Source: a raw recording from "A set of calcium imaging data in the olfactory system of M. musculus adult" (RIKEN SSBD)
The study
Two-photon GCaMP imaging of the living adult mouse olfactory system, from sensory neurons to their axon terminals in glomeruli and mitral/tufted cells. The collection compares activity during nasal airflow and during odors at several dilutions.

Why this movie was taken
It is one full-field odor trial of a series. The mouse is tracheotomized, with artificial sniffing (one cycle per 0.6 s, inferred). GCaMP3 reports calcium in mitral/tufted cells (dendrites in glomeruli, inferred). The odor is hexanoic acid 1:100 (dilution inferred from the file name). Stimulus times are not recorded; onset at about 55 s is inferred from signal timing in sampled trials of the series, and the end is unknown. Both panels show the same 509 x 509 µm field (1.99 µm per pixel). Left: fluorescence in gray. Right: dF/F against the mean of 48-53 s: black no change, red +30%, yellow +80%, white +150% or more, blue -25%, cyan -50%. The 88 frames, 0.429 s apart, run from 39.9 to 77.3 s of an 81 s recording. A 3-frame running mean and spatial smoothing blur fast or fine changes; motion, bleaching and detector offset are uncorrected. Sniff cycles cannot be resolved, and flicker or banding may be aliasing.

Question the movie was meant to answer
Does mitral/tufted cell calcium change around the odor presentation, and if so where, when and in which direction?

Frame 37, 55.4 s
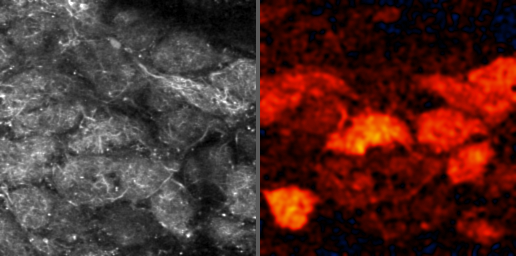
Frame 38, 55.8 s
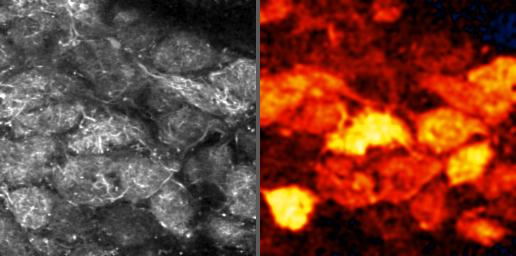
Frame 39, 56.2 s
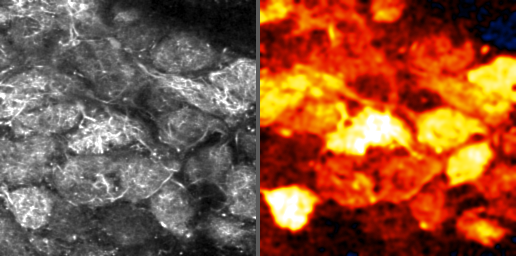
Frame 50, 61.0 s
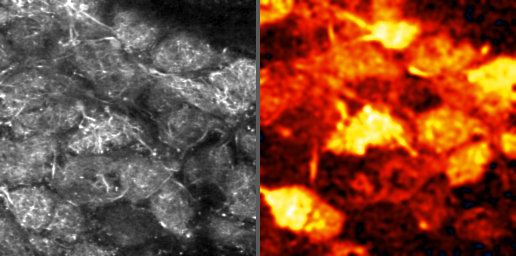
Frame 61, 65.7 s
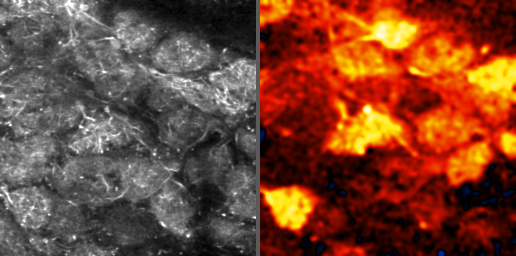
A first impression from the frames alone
A glomerulus-sized patch shows the inverse pattern: nearly silent during the odor, excited after it. Seen: while all neighbours are strongly active (56-65 s), this patch is the least active island among them (about +10-13%, nearly black around 60-61 s). Its contrast starts to vanish near 67-68 s. By 70.9-73 s the same place is raised (about +18% to +30% near 71.7 s) while the dim glomerulus beside it is below baseline, and it is near baseline by 76 s. The notes describe the quiet island and the later rise separately and never link them as one reversed response. Known: mitral/tufted cells can show off or rebound responses after inhibition. Inference: light spilling from bright neighbours would add signal during the odor, so the true odor-time change may be zero or negative. That would make this an inhibited glomerulus that rebounds, or one held down by its neighbours. Spillover from the bundle is a weaker explanation for the late rise, because spillover should have been larger during the odor, when the bundle was brighter.

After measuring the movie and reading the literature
Weak odor patch brightens late, in one trial
A small glomerulus-sized patch of mouse olfactory bulb barely responded during the odor in all three trials, but only in one of them did it clearly brighten more afterwards, and it was never shown to be inhibited.

What speaks against the finding comes first. The patch's late excess over its odor level is present in mean brightness in 1 of 3 trials, and it is never below baseline. Repeats give +11% then +9%, and +11% then +8%; choosing the best late window does not rescue them. Stimulus and airflow times are missing, so offset-locking cannot be tested.

The patch itself is real: a rounded island about 70 by 40 um between the dendrite bundle and the dim glomerulus, and the quiet spot in all three trials. In the main trial it goes from +14% during odor to +23% at 70.8-73.1 s, peaking at +28%, baseline SD 1.5%, while the dim glomerulus goes from +76% to -10%. Few of 638 same-shaped tiles match it (1.3% by texture, 2.2% by dF/F), though it was chosen after being noticed. It begins rising before its neighbors collapse (+12% to +16%).

Is it inhibited during odor? Out-of-focus light adds haze but little fine texture, so I measured the patch's own texture. A dark gap with +49-65% mean dF/F gains only 0-6%, the dim glomerulus 138%. The patch gains 15% in odor and 47% after. In the repeats it gains 15/23% and 1/1%. Its shrunken center gives +12/+62, +6/+30 and -8/+6%, so a weak odor-low, post-high pattern may recur there, depending on the mask. Rim subtraction reaches zero at factors of 0.65-0.76. Thus the odor-time signal may be weak or nil; inhibition is allowed, not shown.

Is the late rise borrowed from the bundle? Not in the main trial: it forms its own hump inside the patch, and the bundle was less active after odor than in the repeats (39.5 versus 53.1 and 51.8%). In the repeats it declines smoothly from the bundle, as spill would. The reader's reason for dismissing spill, that the bundle was brighter during odor, is wrong: 39.1% then 39.5%.

Best account: trial-variable late excitation of a weakly driven glomerulus. Cause and mechanism are untested. Blurring could make a silent patch look weakly active but would not make its separate late hump. The clearer reversal is nearby: a lower glomerulus is -10% during odor in file 9 (texture -29%) and +33% after.

OFF and inhibited responses are known in this layer (nearest opened paper PMC3578271), and diverse mitral/tufted time courses with this odor in PMC8059884. What is left as new is one single-trial example. The source paper was not found, so its Figure S4 is unchecked.

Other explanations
1. Inhibited or held-down glomerulus masked by spilled light, then rebound: about 17%. For: subtracting the dark rim reaches zero at factors 0.67, 0.65 and 0.76, so odor-time brightness could all be spill; innermost texture is post above odor in 3 of 3. Against: negative values need a factor above these, and the rim is contaminated by bright neighbors; texture is never clearly negative (lowest -8%, and -11% at the widest filter with range -18 to 0), while the same test gives -29% (-33 to -24) in a truly suppressed lower glomerulus in file 9.
2. Spillover from the bundle: about 10% for file 7's late rise, but likely for much of the repeats' late signal (smooth decline with distance). Against in file 7: separate hump, and bundle post-odor activity lower than in the repeats (39.5 vs 53.1, 51.8%) while the patch is higher.
3. Focus shift or motion: about 5%. No lateral drift; quiet-region texture correlation 0.91-0.96 across trials; several inactive puncta stay within about 6% post-odor in file 7. Small axial shift not excluded.
4. Spontaneous or airflow-related fluctuation unrelated to offset: about 8%. Peak comes about 4 s after neighbors collapse, in one trial; no breathing trace.

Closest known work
Nearest: PMC3578271 (opened, passages): two-photon imaging of mouse juxtaglomerular neurons in vivo, with OFF responses verified by three stimulus durations, and INHIBITED cells. Same: calcium rise after odor in the glomerular layer. Differs: cell bodies, synthetic dyes, offset-locking shown. Left as new here: only a single-trial example in mitral/tufted neuropil with unknown offset.
PMC8059884 (opened, passages): glutamate and calcium on mitral/tufted dendrites, with facilitating, adapting and suppressive responses; hexanoic acid is the example of a slow facilitating rise. Same compartment and odor; no post-odor excess in passages read.
PMC11908152 (opened, passages): suppression of subsets of mitral/tufted glomeruli grows with excitation. Same: quiet among active; late excitation not covered in passages read.
PMC3610170 (opened, passages): mitral/tufted GCaMP2; odor offset can give apparent responses from sniff bursts in awake mice. A rival; sniffing here is artificial (inferred).
PMC6397952 (opened, passages): mitral/tufted units sensitive to concentration increase or decrease, likened to ON/OFF.
PMC5890244 (opened; abstract): sister cells with excitatory and inhibitory responses.
PMC4585128 (opened): habituation after 30 s odor.

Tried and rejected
Fixed-scale copy of the bundle: rejected in the main trial (predicts +14%, observed +35% post) and overpredicts the repeats (+25 vs +14, +24 vs +11). Mixing of bundle, dim glomerulus and gap: fails in the main trial, but coefficients vary between trials (bundle 0.10-0.18, gap 0.14-0.36) so it is supportive only. Rim subtraction: sign depends on the factor, so not used to claim inhibition. Choosing the best late window does not rescue the repeats' brightness. Shrinking the mask does give a weak texture difference in both repeats, which goes against a flat 'does not repeat'. Motion or focus not supported. Saturation about 0.1% of gray pixels.
Processing: the 3-frame mean and 4 um blur can soften timing and mix neighbors, and could make a silent patch look weakly active; they cannot create a late rise larger in the patch than in the tissue between it and the bundle. Truly raw frames were not available, so the proposed unsmoothed-ROI check could not be run.

